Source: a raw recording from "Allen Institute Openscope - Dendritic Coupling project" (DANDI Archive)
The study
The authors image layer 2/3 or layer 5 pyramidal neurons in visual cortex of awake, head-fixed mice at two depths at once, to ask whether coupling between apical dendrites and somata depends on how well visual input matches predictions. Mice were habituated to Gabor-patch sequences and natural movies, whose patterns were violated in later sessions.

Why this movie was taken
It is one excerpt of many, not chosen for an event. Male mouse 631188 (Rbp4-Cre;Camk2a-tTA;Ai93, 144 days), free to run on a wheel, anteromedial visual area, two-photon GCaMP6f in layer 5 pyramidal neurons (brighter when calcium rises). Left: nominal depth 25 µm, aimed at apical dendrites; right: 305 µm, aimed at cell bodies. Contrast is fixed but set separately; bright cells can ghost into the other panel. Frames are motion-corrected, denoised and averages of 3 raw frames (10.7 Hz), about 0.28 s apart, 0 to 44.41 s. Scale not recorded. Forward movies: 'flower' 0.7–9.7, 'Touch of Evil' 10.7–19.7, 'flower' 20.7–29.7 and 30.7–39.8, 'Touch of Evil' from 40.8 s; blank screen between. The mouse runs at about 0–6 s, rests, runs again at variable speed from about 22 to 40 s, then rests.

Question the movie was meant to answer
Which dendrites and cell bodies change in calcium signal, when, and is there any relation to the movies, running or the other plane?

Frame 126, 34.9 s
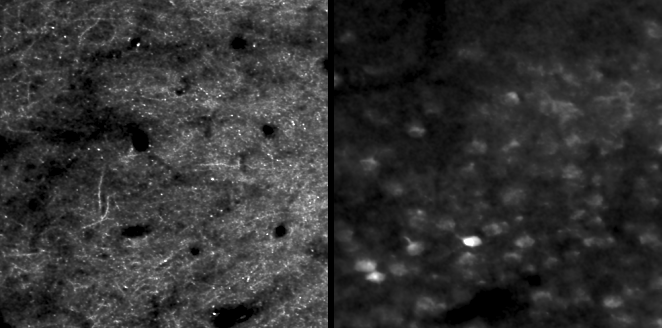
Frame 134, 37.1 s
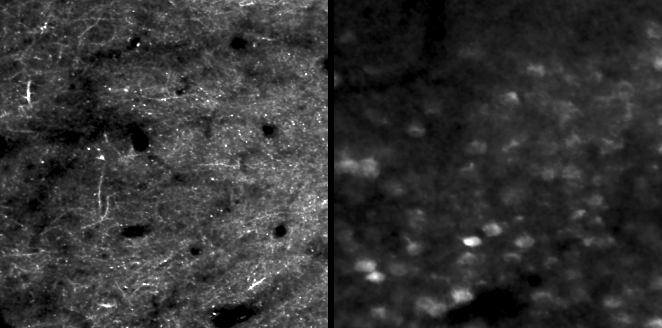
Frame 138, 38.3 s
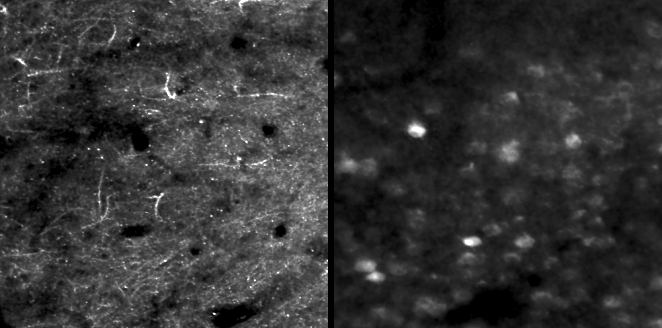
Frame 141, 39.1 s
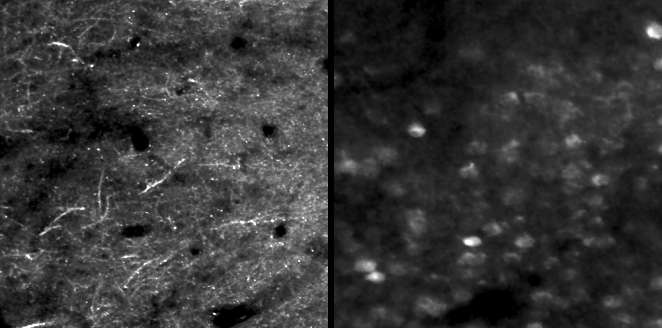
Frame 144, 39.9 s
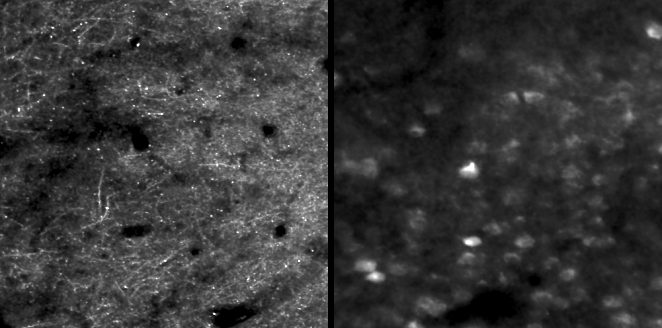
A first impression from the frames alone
A soma lights with the same layer 1 processes in its unrepeated bouts but not in its movie-repeated bouts. The soma and the same separate processes lit together at 32.4 and 38.3 s. The processes stayed dark in its bouts at 11.2-11.5, 41.6 and 42.5 s. The notes explain this by bout size, but the 41.6 s bout is also strong in the close-up, so size may not be the whole reason. The bouts without the processes at 11.2-11.5 and 41.6 s repeat after 'Touch of Evil' onset, at rest. The bouts with them came during running in the third 'flower' and were not noted at matching times in the other showings. One reading is that sensory-locked bursts stay near the soma while state-driven or top-down bursts engage the tuft. Burst size, running and movie are confounded, and many tufts were active at 38.3 s.

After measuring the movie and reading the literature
Cell's surface branches light only in biggest bouts
A deep nerve cell and two surface branches, probably its own, lit together in its two largest of five activity bouts; in the three smaller bouts the branches were dark or nearly so, but bout size, running and film all changed together and the surface recording loses weak signals, so the movie cannot show that film or running controls the branches.

The deciding test, bouts of equal size with and without running or movie lock, could not be run: this cell fires only five bouts in 44 s and none are matched.

In 2 of 5 bouts, the largest, at 32.4 and 38.3 s, two separate layer 1 processes light in the same frames. Of 75 cell bodies this one matches them best, and no circular shift reproduces the match. That they are its own tuft is inferred, not traced.

In the other 3 bouts the processes are dark or nearly so. The reader's timing facts hold: in both showings a dark bout comes 0.5-0.8 s after 'Touch of Evil' onset, at rest, while the lit bouts are not matched in the other 'flower' showings.

Size gives the same split. The right panel clips, so the 41.6 s bout looks nearly as bright as the largest; unclipped pixels put it at about 0.6, and it is shorter. The upright process then shows about a fifth of its full pattern, and the beaded one none.

Leaked light is the useful control, since it cannot depend on dendrites. The soma's ghost appears in the two large bouts and is absent at 41.6 s, where proportional leakage predicts about 29 units. Ghosts also vanish in smaller bouts within running, while in a brighter movie they are nearly proportional. The shallow plane thus renders weak signals unfaithfully. Denoising, done before the movie was made, could have produced much of the darkness, but the record does not name the method, so this cause is untested. Averaging three frames would also dilute the shortest bouts.

Some measurements go against a simple size rule. One cell's ghost nearly failed at 0.95 of its largest bout. One soma's process was bright in one rest bout and dark in another of similar size. In another pair, the smaller running bout had the brighter process, as the state reading predicts. Yet that pair, which passes the chance control, also lights at rest during 'Touch of Evil', so rest does not prevent process signals. No gross focus change was found.

Francioni et al. (PMC6974354, opened) already report that about 40% of layer 5 somatic events are not seen in the distal tuft, mostly small ones, with no effect of visual stimulation or locomotion. Gillon et al. (PMC10860604) consider context-dependent coupling possible. I found no paper from this dataset.

The coincidence is real in this one cell. The missing processes are most simply explained by bout size and an unfaithful shallow recording; film- or state-gated coupling is neither shown nor excluded.

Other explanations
1. Movie-locked bouts stay near the soma; state-driven or top-down bouts reach the tuft (about 10%). For: both process-lit bouts fall in running and all three others at rest. Process components average 5.8 per frame while running fast against 1.9 at rest. The (124,295) pair leans this way. Against: size divides the five bouts identically; rest does not prevent process signals. In pair (124,295), whose co-lighting passes the shift control (0 of 600), the process lights at rest during 'Touch of Evil' at 14.2 s. A second pair, (282,301), does so at 13.4 s but is marginal (p 0.012 and 0.053). The 42.5 s bout is dark but not shown to be movie-locked.

2. Purely biological amplitude threshold (back-propagation fails in small bouts). Part of the main explanation; inseparable without undenoised data.

3. The processes belong to another, unimaged cell that fires with this one (about 10%). Chance coincidence is rejected by the shift controls, but only two co-lightings exist and no connection was traced.

4. The processes are crosstalk. Rejected: thin, and away from the soma-shaped ghost.

5. Focus shift hides them at rest (about 5%). Similarity of quiet pixels to the mean image is 0.943 in running and 0.942 at rest; 0.939 at frame 150 and 0.944-0.946 at frames 117-118. No gross focus change, but a shift of a few micrometres is not excluded.

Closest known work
PMC6974354 (Francioni et al. 2019, eLife; opened), the nearest. Same: layer 5 soma, trunk and tuft calcium in awake mice, running or still. About 40% of somatic events are not seen in the distal tuft, mostly small ones, and a few large events also fail. Different: V1, gratings or darkness, mainly GCaMP6s, sparse labelling. It found no effect of visual stimulation or locomotion on coupling or on the curve relating amplitude to event loss, which argues against the reader's reading. Left as new: nothing beyond a single-cell example in AM with natural movies.

PMC10860604 (Gillon et al. 2024, J Neurosci; passages opened). Somata and distal apical dendrites with pattern-violating stimuli, not recorded in the same neurons. Its discussion calls coupling imperfect and potentially context-dependent, which leaves the reader's idea open, and asks for simultaneous multiplane imaging.

PMC10192216 (related OpenScope dataset paper; not opened).

PMC13537764 (tuft and soma encoding differ in frontal cortex; not opened).

Beaulieu-Laroche et al. 2019 is known only as cited in PMC6974354: coupling not altered by visual stimulation or locomotion.

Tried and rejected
- Reading soma size from clipped pixels: up to 52% of soma pixels clip in the large bouts, so I used the unsaturated halo and never-clipped pixels.
- An apparent negative P1 at 42.5 s in the template test: its baseline contains the 41.6 s peak.
- Finding the pair in the Gabor movie of the same field: the soma is silent there. A late P1-area rise in its last frame is uninterpretable.
- Other post hoc soma-process pairs: three were given shift controls; this cell's and (124,295) pass, (282,301) is marginal. The rest were not controlled and are not used.
- Searching for a paper on the denoiser: not found.
- Lead or lag between soma and process: not attempted; averaging three raw frames and denoising blur the onset.

